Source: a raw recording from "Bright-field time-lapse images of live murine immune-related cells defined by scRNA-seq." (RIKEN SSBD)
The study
The depositors filmed single live mouse cells without labels, then isolated each with an automated cell picker and assigned its type by single-cell RNA sequencing. One set covers three cell lines (T cell, leukemia, hematopoietic progenitor), apparently imaged as a mixture (inferred from the file name); another covers primary blood CD4+ T, CD8+ T and B cells.

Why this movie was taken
It is one of many recordings pairing a cell's appearance and behaviour with its sequencing-defined type, and was not chosen for any event. This cell was typed as the leukemia line. Greyscale transmitted light, Nikon Ti2-E inverted microscope, 20x objective, one focal plane; brightness is optical contrast and depends on focus, not a reporter. 30 frames, 1 min apart, 0 to 29 min. The field is a 32 x 32 µm crop, enlarged 4x (bicubic) from 100 x 100 px to 0.08 µm per pixel, so fine detail is limited; contrast is fixed and no frames were dropped or averaged. The crop appears to be re-centred on the cell (inferred), so travel across the dish cannot be read. Any other cell in view is of unknown type. No treatment or control is recorded; medium, temperature and substrate are unknown.

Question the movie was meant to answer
What do the shape, outline, internal texture and surroundings of this cell look like over 29 minutes, and do they change?

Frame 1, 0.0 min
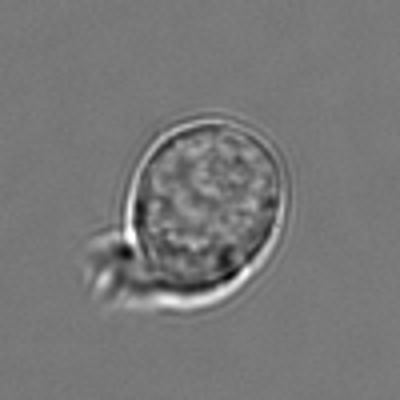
This is a single living mouse leukemia cell, typed afterwards by its RNA. Cells of this kind generally have a large nucleus, a thin layer of cytoplasm packed with mitochondria and vesicles, and an actomyosin cortex under the plasma membrane. Cortical tension pulls such weakly adherent cells toward a sphere, while local actin assembly or cortical weakening pushes out ruffles, blebs or a trailing uropod. Half an hour of unlabelled imaging tests whether this balance holds or the cell remodels its surface and contents; nothing is known to have been added.

At the start the cell looks intact, with a continuous, smooth outline around a body about 12–13 µm across and a mottled interior. That texture probably mixes chromatin with overlying organelles, and no nuclear boundary can be traced with confidence. A few dense spots near the membrane may be granules, vesicles or lipid droplets.

The cell is not symmetrical: its body tapers into a blurred, knobby projection a few micrometres long at one pole. The body's outline runs into its base, which favours a cell protrusion, possibly a uropod or a ruffle lying partly out of the focal plane. Attached debris or a membrane fragment remains possible, and whether it moves will help decide.

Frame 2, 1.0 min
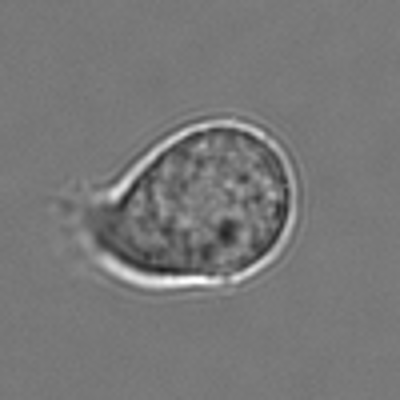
The cell has polarised further within one minute, drawing its rounded body into a teardrop about 16 µm long that narrows into the projecting pole. Both flanks now run smoothly into that pole and granular cytoplasm reaches well into the taper, which strengthens the case for a true cell extension over stuck debris. The knobby mass there has given way to a blunt end with a faint, ragged fringe, probably thin ruffles or fine membrane fibres partly out of focus.

Such rapid reshaping would fit actomyosin contraction squeezing the body toward a uropod, or actin-driven protrusion at a front. Against the faint fixed texture of the background, the cell's centre has moved about 2.6 µm toward the side where the projection first stood, with the far side of the body drawing in by about 3 µm. That leans toward a front, though one step is not enough to settle it. The pole also sits some 35–40° further round the cell, so either the cell turned or the extension was rebuilt alongside the first.

The interior has rearranged too: a dense spot, possibly the granule seen earlier near the membrane, now lies deeper, although rotation or a focal shift could explain this. The outline stays continuous along the body, with no sign of lysis.

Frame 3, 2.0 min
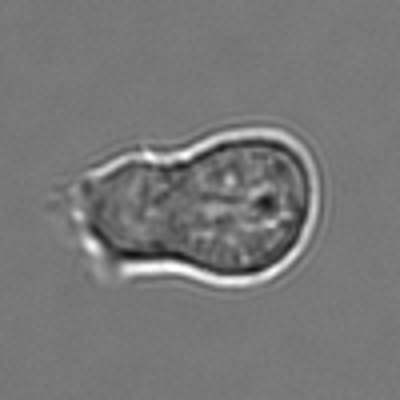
The cell is now moving lobe-first. Against the fixed background texture its centre has travelled about 6 µm in this minute, with the lobe's tip advancing about 7 µm and the rounded end following by about 5 µm. It keeps elongating as it goes, to about 19–20 µm, and its narrow pole has filled out into a broad lobe separated from the rounded body by a shallow waist. The body is slightly slimmer, so cytoplasm has probably been pushed into the lobe while actin assembly or local cortical weakening let that pole expand. The uropod reading now looks wrong: the pole widened and leads the movement, as an advancing front would.

The lobe's finer, fainter texture suggests fewer large organelles there, and its slanted, beaded end with a trace of fringe may be ruffling membrane. The waist could be a band of actomyosin contraction, or simply the junction between the lobe and a body held wide by the nucleus. A cleavage furrow is possible, but no separated chromosome masses support it. The dense spot, if the same granule, lies near the trailing rounded end.

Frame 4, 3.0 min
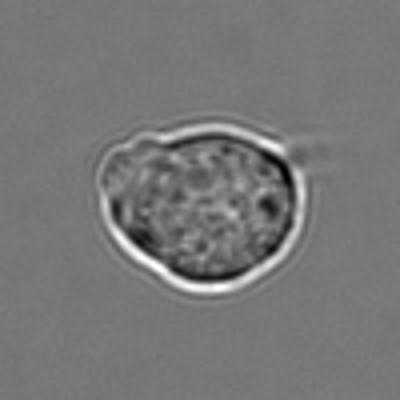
The cell has stopped advancing and taken its broad lobe back within a minute, shortening from about 20 to 16–17 µm and becoming slightly wider, as expected if the lobe's cytoplasm flowed back rather than being lost. Relative to the fixed background, the lobe's tip withdrew about 3 µm while the rounded end came up by about 1 µm, so the centre stayed put and the ground already gained was kept. Cortical actomyosin probably rebuilt or contracted around the lobe while adhesion there was weak. The waist has vanished, so the cleavage furrow considered earlier now looks very unlikely.

A small pale bulge about 3 µm across remains near the former lobe. Its thin, rounded outline and sparse contents suggest a bleb or residual ruffle, though one frame cannot show whether it is growing or retracting.

At the opposite end, a faint fringe interrupts the outline. This is the end that trailed during the advance, so retraction fibres are a likely reading, although a new protrusion there is possible. The dense spot, if the same granule, has stayed near that end, which argues against a simple half-turn carrying the old fringe round. Granular texture now fills most of the body, consistent with organelles mixing back through it.

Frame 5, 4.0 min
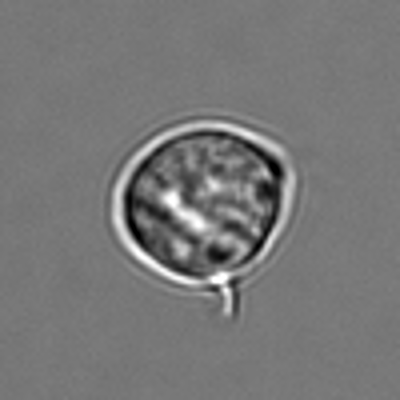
The cell has rounded up within a minute, taking back the pale bulge and shortening from 16–17 µm to about 13–14 µm. Its width has hardly changed, so the smaller footprint probably means it has become taller rather than lost volume. Cortical actomyosin tension, no longer opposed by a protrusion, would explain the nearly circular, unbroken outline.

A thin, sharp stalk about 3–4 µm long and 1 µm wide now projects from one side, with a refractile knob at its base. It may be a retraction fibre or membrane tether left where the cell still sticks, or a slender uropod. The faint fringe has gone from the opposite pole, leaving a blunt corner, so this is either a new structure or the old one brought round and into focus by rotation.

The interior is coarser, with a bright bar about 4 µm long and two prominent dense spots, so the earlier granule can no longer be followed confidently. The bar could be a nuclear cleft, membrane fold or organelle cluster; a changed focal level may contribute, and it is not enough to call a metaphase plate.

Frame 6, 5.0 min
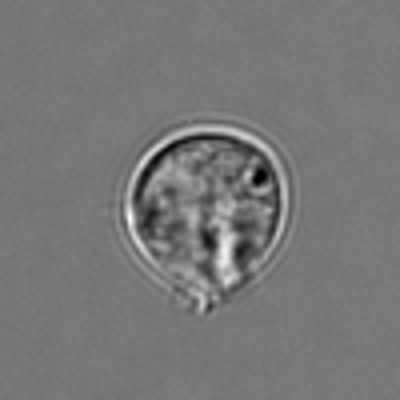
The cell is polarising again from its rounded state: it has narrowed from about 14 to 13 µm across and drawn one side into a short, blunt cone, while the opposite side stays smoothly rounded. The cone sits close to where the stalk stood on the cell, so the stalk has probably shortened or been absorbed as cytoplasm entered its base, although detachment or loss of focus cannot be excluded. Against the fixed background the cell slid about 2.5 µm away from its blunt corner and the tip of this pole moved about 4 µm sideways, so the stalk was not pinning the cell to one spot. Only a ragged tip 1–2 µm long remains, perhaps folded membrane or small ruffles. The outline is faint there, but no contents have spilled out, which argues against rupture.

A pale bar about 4 µm long, possibly the one seen before, now points toward the cone, having swung some 45°. The pole shifted much less round the cell, so simple in-plane rotation cannot explain both; the cell may have rolled, or its contents realigned. This further weakens the metaphase-plate reading. One compact dense spot, probably a granule or vacuole, lies near the membrane away from the cone, but cannot be matched securely to either earlier spot.

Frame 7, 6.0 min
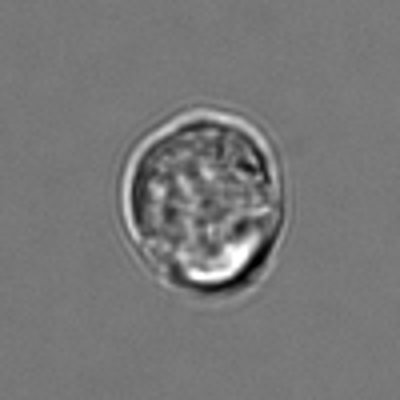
The cell has turned its pointed cone into a broad, rounded cap within a minute, while its overall size has barely changed (about 13 by 15 µm). The ragged tip is no longer visible, so it was probably absorbed as cytoplasm filled the pole, although it could have moved out of focus.

A strongly refracting crescent about 7–8 µm long now lines this cap, with contrast reversed relative to the rest of the rim. That margin probably lies at a different height, so the cell may be lifting or folding a thick ruffle there, or pushing out a bulge above or below the focal plane. Contrast alone cannot show new material gathering.

The opposite pole has become slightly peaked, suggesting uneven cortical tension or a weak second protrusion. A flattened dense spot remains close to the earlier granule's place, which argues against a large in-plane turn if they are the same. The pale bar is no longer distinct, making a stable nuclear cleft or metaphase plate less likely.

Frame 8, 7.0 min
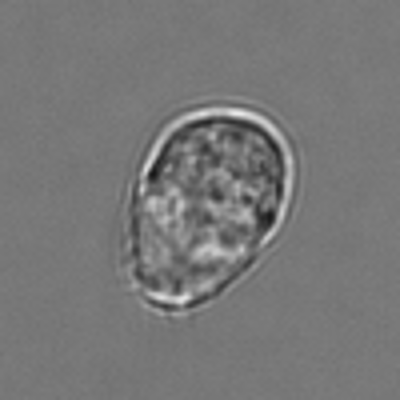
The cell is extending a broad lobe again, stretching within a minute from about 15 to 17 µm and slimming to about 12 µm. Cytoplasm has probably moved into a region where the cortex yielded or actin pushed outward, while the peaked opposite pole has smoothed into a taut dome. The lobe has no waist this time.

The strongly refracting crescent has largely gone, leaving a strip about 3–4 µm long at the lobe's tip. A thick fold or bulge may have flattened out and supplied membrane for the lobe, though a change of height could also erase that contrast. The lobe's axis lies some 40° round from the crescent's centre, so the cell turned or expanded mainly to one side of it.

The lobe's rim contrast is reversed relative to the body's, suggesting a thinner or differently tilted margin, and a faint fringe on one flank may be ruffled membrane. Dense wedges mark both shoulders, where the rim changes; they may be edge effects, so the earlier granule cannot be followed reliably.

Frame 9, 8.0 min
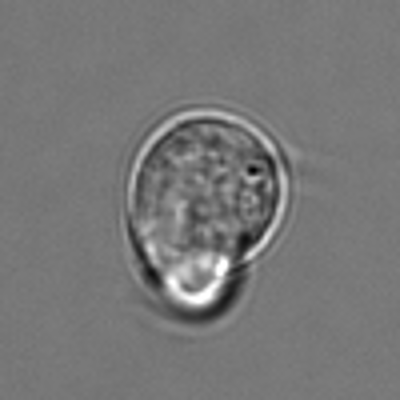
The cell is gathering its broad lobe into a compact, rounded cap and has begun to move the other way. Against the fixed background the body shifted about 2.3 µm toward the flank away from the lobe, while the lower end of the cap did not advance. The body rounds up to about 13 µm across and overall length has hardly changed (about 16–17 µm), so cytoplasm has probably been redistributed between lobe and body, with cortical tension narrowing the lobe's base. On one flank the body's rim ends at a sharp notch and seems to overlap the cap, which suggests a bleb-like bulge or folded lobe tilted above or below the body.

The cap's strongly refracting, contrast-reversed U resembles the crescent at 6 minutes. Its return makes my suggestion that a fold was used up as membrane less convincing; the pole may instead be moving repeatedly through focus.

Faint straight streaks about 3 µm long now leave the body's flank, well away from the cap. They are on the side the body is moving toward, so thin filopodia or a fine ruffle fit better than retraction fibres left behind. A compact dense spot near that flank is probably a granule or vacuole returning to focus, but its identity with earlier spots is uncertain.

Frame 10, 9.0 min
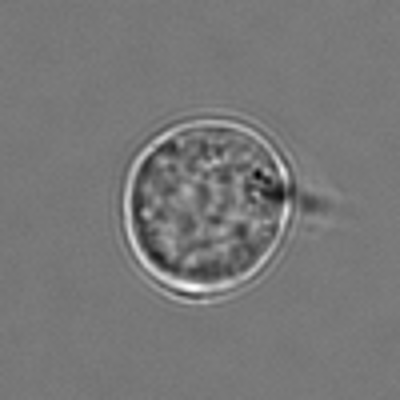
The cell has rounded up a second time, absorbing its cap within a minute and shortening from about 16–17 µm to a nearly circular 13–14 µm. It also kept moving away from the cap: its centre advanced about 3.5 µm against the fixed background, so the cap was partly pulled in and partly left behind as the body moved off. Cortical actomyosin tension, with nothing left to oppose it, would draw the cap's cytoplasm back; the smaller footprint probably means a taller cell. A slightly thickened stretch of rim at the cap's former site may be its last remnant. The dense spot keeps almost the same place within the cell, near the flank and beside a smaller companion, so the cap was probably retracted and not turned out of view, although a tilt beneath the body remains possible.

On that flank, the faint streaks have given way to a blurred tail about 5 µm long, with a dense wedge where it meets the body. Over the last two minutes the cell has moved toward this side, so a trailing uropod or retraction fibres are unlikely; a thin new protrusion, partly out of focus, fits better. The rounded body and side projection resemble the state at 4 minutes, but the two projections stand about 12 µm apart on the dish, so one persistent attachment cannot explain both.

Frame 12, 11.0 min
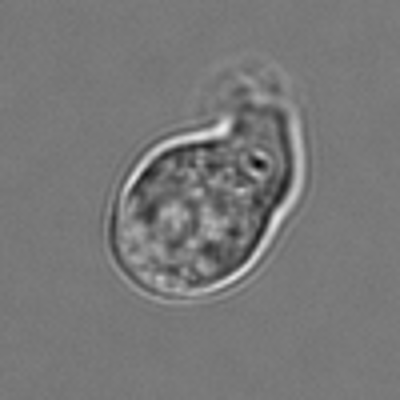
The cell has broken out of its rounded state and is advancing lobe-first again, covering about 2 µm in the first minute and 4 µm in the second against the fixed background, with its rear drawn along behind. By 10 min a clear, smooth-edged bulge about 3–4 µm long, almost free of granules, had swollen from the flank that carried the tail, while the body's edge still showed as a dense line at its base. This suits a bleb, where pressure pushes membrane off a weakened cortex, though a thin actin-rich lobe partly out of focus would look similar. The tail was probably the start of this protrusion.

By 11 min that dividing line has gone and granular cytoplasm reaches into a lobe with a neck about 6 µm wide, stretching the cell to about 19 µm. A faint fringe 2–3 µm deep at the tip is probably ruffling membrane, so actin may now be extending the lobe.

The tip has swung well round the body, yet the dense spot stayed on the same flank and now lies at the lobe's base; the lobe probably grew to one side without the whole cell turning. The spot is therefore on the cell's leading side.

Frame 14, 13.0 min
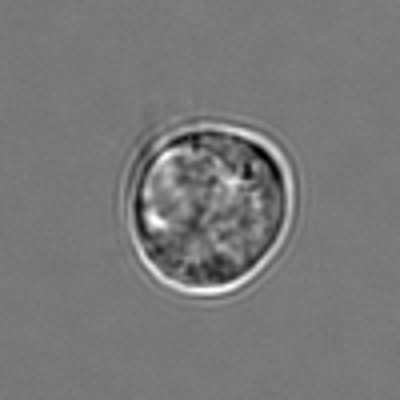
The cell has swung its lobe round, moved after it, and then withdrawn it, rounding up for the third time. At 12 min the lobe pointed some 50–60° away from its 11 min direction, with the cell still about 20 µm long. The dense spot kept its place at the lobe's base, so the lobe was probably rebuilt sideways, collapsing on one flank while expanding on the other. Meanwhile the whole cell travelled about 3 µm against the fixed background, broadly along the new lobe.

By then its tip was smooth and nearly free of granules, without the earlier fringe. That weakens my suggestion that ruffling actin had taken over and better suits renewed bleb-like, pressure-driven expansion, although a smooth actin-rich lobe would look similar.

By 13 min the cell is nearly circular, about 13 µm across. The rear came forward by about 3 µm while the lobe's tip drew back by about as much, so the body partly caught up with its front and cortical actomyosin probably pulled in the rest. The dense spot remains on the same side, beside a dark crescent that may mark the lobe's last remnant. On the opposite side a pale arc has appeared inside the rim, possibly a nuclear edge or a fold above or below the body. Roundings at 4, 9 and 13 min suggest repeated, reversible cortical activity in a cell that stays intact.

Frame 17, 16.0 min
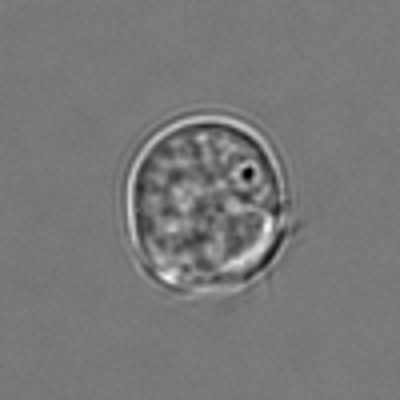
The cell moved its surface activity from one side to the other while making little headway, and the body stayed about 12–14 µm across. By 14 min it had drawn one flank into a slight taper ending in a straight stalk about 5 µm long. A minute later only a refractile stub remained, and by 16 min it was gone. From 14 to 15 min the cell moved about 2 µm directly away from that flank, against the fixed background, which suits a trailing membrane tether or slender uropod being reeled in by cortical tension, though a sheet-like ruffle seen edge-on is possible.

The cell now carries a shallow, contrast-reversed cap about 7–8 µm wide on the roughly opposite flank, with faint streaks at its edge, probably retraction fibres or fine ruffles. The dense spot, compact and pale-haloed like a vesicle or lipid droplet, kept its place, so simple in-plane turning cannot explain the switch; local cortical weakening or actin assembly at a new site is more likely.

The pale arc at 13 min lay where the stalk then emerged and soon vanished, so a membrane fold now seems likelier than a nuclear edge.

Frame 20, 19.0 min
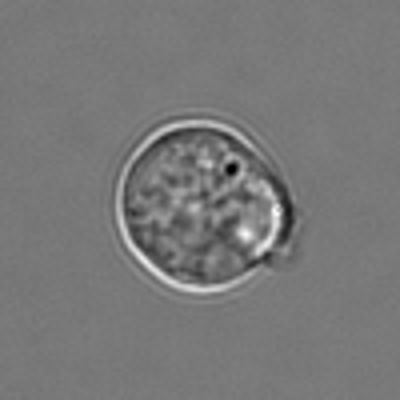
The cell cycles through protrusion again, briefly at two sites, but gains no ground: its centre ends within about 1 µm of its 16 min position on the dish. At 17 min the broad cap had flattened to a small refractile knot, while a blurred, stalk-like projection about 3 µm long stood on the roughly opposite side, near the earlier stalk's site. Its reappearance weakens my claim that the stalk was reeled in; it may simply have left focus, although a new tether or ruffle is possible.

By 18 min that projection was no longer visible and the cell had stretched to about 17 µm, with a broad lobe extending beside the knot and the centre shifting under 2 µm toward it. Now the body is nearly round again at about 14 µm, with only a contrast-reversed cap 6–7 µm wide, and the shift has been undone, so cortical tension has probably drawn most of the lobe back.

The cap faces some 50° away from the lobe's direction, yet the dense spot has moved only about 1–1.5 µm, slightly inward. Local remodelling therefore fits better than simple turning: one flank of the lobe probably collapsed while the other persisted. The faint fringe beside the cap may be residual ruffles.

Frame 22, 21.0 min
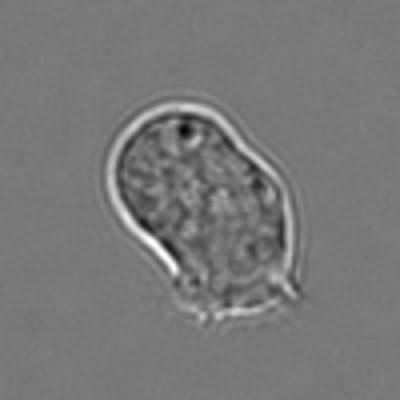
The cell has set off lobe-first, moving about 3 µm in the first minute and 7 µm in the second against the fixed background. By 20 min it had drawn the capped flank into a taper about as long as the body is wide, ending in a kinked, narrow projection about 4 µm long, probably folded membrane or the first ruffle of the new front. By 21 min that pole has widened to about 9–10 µm, with granular cytoplasm throughout most of it, the body behind has slimmed to about 11 µm, and the cell is about 18–19 µm long. The rear edge came forward by about 6–7 µm in that minute, nearly as much as the front, so the rear was retracted as the lobe advanced, probably by actomyosin contraction.

The lobe ends in a thin, sparsely granular margin about 2 µm deep, with a beaded edge and a short spike at one corner, possibly what remains of the projection. This suits actin-driven ruffling better than a smooth bleb, so the cell may use both modes.

The pole swung some 35–40° while the dense spot, carried forward less than the rest of the cell, ended nearer the rounded rear. Simple rotation cannot explain that; the lobe was probably rebuilt sideways as the contents were displaced.

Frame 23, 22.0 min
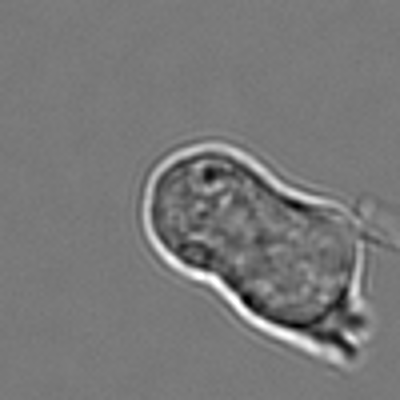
The cell keeps travelling lobe-first, about 4 µm in this minute against the fixed background, and has shifted much of its volume into the new lobe. The lobe has widened to about 12 µm and the rear has slimmed to about 10 µm, with only a shallow waist between them. Cortical contraction around the rear and waist probably pushed the contents forward. The outline now covers roughly 40% more area than at the last rounding, so the cell has probably become flatter. Coarse granular texture fills the lobe almost to its rim, and the nucleus may have moved in too, though no nuclear edge can be traced.

The lobe's thin beaded margin has been replaced by two structures at the corners of the leading end. One is a wedge 3–4 µm long of clear, knobby membrane, set off by a dark curve around the rounded contents and probably a folded ruffle. The other is a faint sheet with straight fibres reaching beyond the crop, perhaps thin ruffles or fine filopodia.

The lobe swung toward the direction of travel by some 20–35° while the dense spot stayed in the rear dome, again suggesting sideways rebuilding. A ring-like body near the rear flank may be a vacuole coming into focus. The waist alone does not indicate division.

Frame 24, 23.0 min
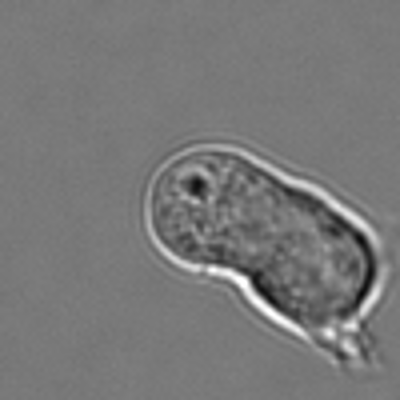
The cell has held its elongated shape this time instead of rounding up, and it has kept moving: about 5 µm in this minute against the fixed background, with front and rear advancing equally and the lobe leading. It remains about 19 µm long without the tuft, with a waist near 9–10 µm, but the lobe has slimmed to 10–11 µm, about matching the rear dome. The fibrous sheet at one corner has gone and that side is now smoothly curved. Cortical tension probably drew it in, though a faint margin just outside suggests part may only have left focus.

The other corner keeps its tuft, now 3–4 µm of refractile beads and short fibres. On shape alone a knobby tuft opposite a smooth dome could be a uropod, but this one sits at the leading end, so folded ruffles at the front are the better reading and the dome is the rear.

The dense spot moved about 1–1.5 µm deeper into the dome and looks broader and haloed, while the ring-like body is no longer distinct; both may reflect a change of height. The waist has not deepened, which again argues against division.

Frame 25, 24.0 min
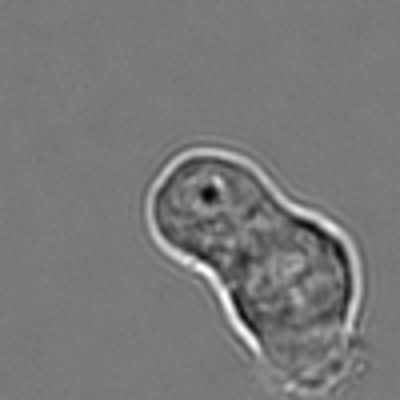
The cell is still advancing, about 5 µm in this minute against the fixed background, and has replaced the compact tuft at its front with a broad, clear apron of membrane about 5 µm deep and 7 µm wide. This takes its length from about 19 to 21–22 µm. Granular contents stop at the apron's base, and both thick body rims fade where it starts, so it is probably a thin, organelle-poor extension. Its beaded edge and curved folds favour actin-driven ruffling over a smooth bleb, and its place at the leading end fits a lamellipodium-like front. The tuft may have been folded membrane that opened out.

The lobe has swung some 15–20° toward the tuft's side while the rear dome followed the cell's path, coming up by nearly 5 µm; the cell is bending or rebuilding its front to one side. The waist is slightly narrower, about 8–9 µm, perhaps from cortical contraction; nothing indicates division. Coarser pale patches in the lobe could be chromatin or organelles, with focus contributing. The dense spot, now sharper, lies about 1 µm closer to the waist, still in the rear.

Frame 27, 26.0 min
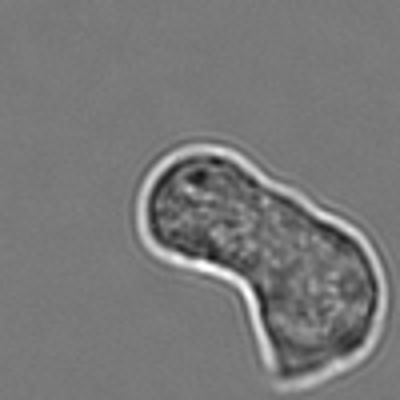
The cell has turned its thin apron back into a filled lobe without rounding up, while travelling about 3 µm in the first minute and 6 µm in the second against the fixed background. By 25 min the apron had given way to a narrow end with a dense, folded corner reaching the crop edge, while a frayed break a few micrometres wide had opened in the lobe's outer rim. By 26 min both were gone and granular contents reached nearly to a smooth, blunt end. Organelles gained about 2 µm on the rear dome, so cytoplasm probably flowed into part of the apron while cortical tension drew in the rest.

The outer flank has bulged past the frayed site, perhaps because the cortex yielded there, while the opposite flank has bent sharply inward, leaving a bean-shaped cell about 22 µm long. The path has curved toward the side to which the blunt end points, so the bend looks like steering. The waist still measures about 8–9 µm, so there is no furrowing. The cell has now stayed elongated and moving since 21 min, outlasting earlier cycles, perhaps through steadier polarity or adhesion. The dense spot has moved about 1.5 µm toward the rear rim and looks flattened, possibly from a height change.

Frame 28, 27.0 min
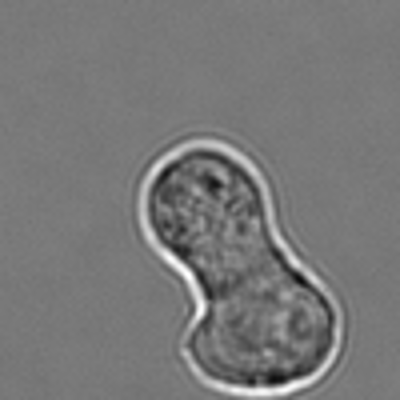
The cell straightened from a bean into a lopsided dumbbell mainly by bringing its rear round behind the lobe. Against the fixed background the dome advanced about 6 µm and swung into line, while the lobe's outer flank moved outward by about 2 µm. The rounded corner that bulges on the inner side lies close to where the lobe's blunt end already stood, so the flank behind it has pinched in more than the corner has grown out. Actomyosin contraction at the rear and at the waist would do this as the front keeps crawling. The whole cell moved about 4–5 µm. A thin, faint rim at the inner corner may still be fresh membrane; its smooth outline would suit pressure-driven bulging.

The waist is still about 8 µm and its sharp notch is one-sided, so division remains unlikely. The contents look more segregated: the dome holds fine granules and several dense spots, while the lobe holds a smoother, rounded area with faint curved edges and a ring-like body. That supports my 22 min guess that the nucleus lies in the lobe, ahead of the waist, though focus may contribute. The main dense spot has been carried along with the rear, shifting about 1.3 µm slightly deeper into the dome.

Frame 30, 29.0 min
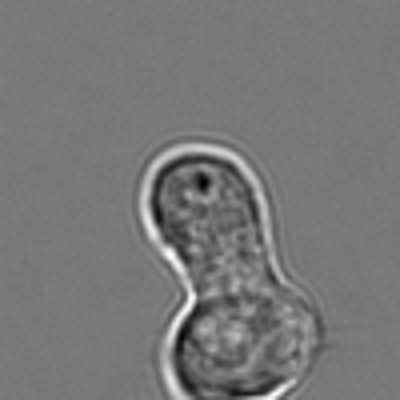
The cell keeps crawling lobe-first, about 4 µm in the first minute and 6 µm in the second against the fixed background, with a waist that shifts along its body as it goes. By 28 min the inner corner had filled out and erased the sharp notch, leaving a straight flank. By 29 min that flank is notched again and the opposite shoulder lies about 2–2.5 µm further from the rear, lengthening the neck. Cortical actomyosin may be contracting at successive places, though the lobe swelling forward would look similar. The waist has narrowed only slightly, to about 7 µm, and its shifting place argues against a furrow.

The lobe's outer flank now has a thin, contrast-reversed edge with faint streaks, probably ruffles or retraction fibres. The lobe runs off the crop, so its length is unknown. Its contents looked evenly granular at 28 min, weakening my 27 min claim of segregation; a dark arc and coarse pale patches now suggest a nucleus again, but focus could explain them. The dense spot stays in the trailing dome.

Over 29 minutes, the cell remodelled repeatedly without visible lysis or completed division, shifting from brief cycles of protrusion and rounding to sustained elongation and persistent crawling.

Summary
This leukemia cell's shape probably reflects a balance: cortical actomyosin tension rounds it, while local cortical weakening or actin assembly pushes membrane out. None of these molecules was labelled, so the mechanism is inferred from outline, texture and movement. Although the crop follows the cell, a faint fixed texture in the background lets its travel be measured.

Through about 13 min, the cell cycled. It grew a lobe and moved about 8 µm with it by 2 min, rounded up by 4 min, then reversed at 7–8 min, rounding again at 9 and 13 min. Its lobes filled or emptied within a minute or two. From 14 to 19 min it made smaller, shifting stalks and caps, plus a brief lobe at 18 min, and made little headway. From 20 min it crawled lobe-first and did not round up before the end. It covered about 40 µm in nine minutes, nearly 5 µm per minute, on a gently curving path, against about 9 µm net in the first twenty. By 29 min it was a dumbbell with a neck about 7 µm wide. It showed no visible lysis or completed division.

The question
The movie answers this partly. The shape and outline clearly change: compact with a side projection (0 min), nearly round with a blunt cone (5 min), lobed (11 min), broadly two-lobed (22 min) and dumbbell-shaped (29 min). The outline covers roughly 40% more area at 22 min than when round at 19 min. It is mostly smooth, interrupted by ruffles, tufts or fibres at active sites.

The interior stays mottled but rearranges, and a dense spot recurs. Nucleus and organelles cannot be identified reliably, because focal height also alters texture. The surroundings show no other cell, only fibres or sheets near this one. The late lobe runs off the crop, because the crop then follows the trailing dome. One cell cannot define its line.

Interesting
1. The cell switched from brief protrusion cycles to persistent crawling at about 20 min. Displacement alone does not prove crawling: a round progenitor cell in another recording was displaced about as fast. Here, however, the cell nearly stops when round and moves toward its lobe when elongated, so self-propulsion is likely. Some cultured leukemia cells polarise spontaneously (chronic lymphocytic leukemia, PMC7010256), so no stimulus need be assumed. Steadier polarity or adhesion could explain the switch, as could chance. Longer recordings of many cells, with actin and myosin reporters and myosin or adhesion inhibitors, would test this.

2. Protrusions looked either smooth and granule-free (10 and 12 min) or fringed and ruffled (11 and 24 min), suggesting mixed bleb-like and actin-driven modes. I am moderately unsure, as focus can mimic both. Membrane and actin labels at one-second intervals, with Arp2/3 or myosin inhibition, would separate them.

3. From 21 to 29 min the dense spot rode in the trailing dome, yet at 10–12 min it lay at the base of the leading lobe. If it is one spot, which is likely after 9 min, the cell re-made its front-rear axis and did not keep a fixed one. Endo-lysosomes gather at the rear of migrating T cells (PMC13503823), so the spot could be one, but a lipid droplet or vacuole would look similar. Lysosome and lipid dyes, with a nuclear label, would identify it and show whether the rear is specified before the cell moves.

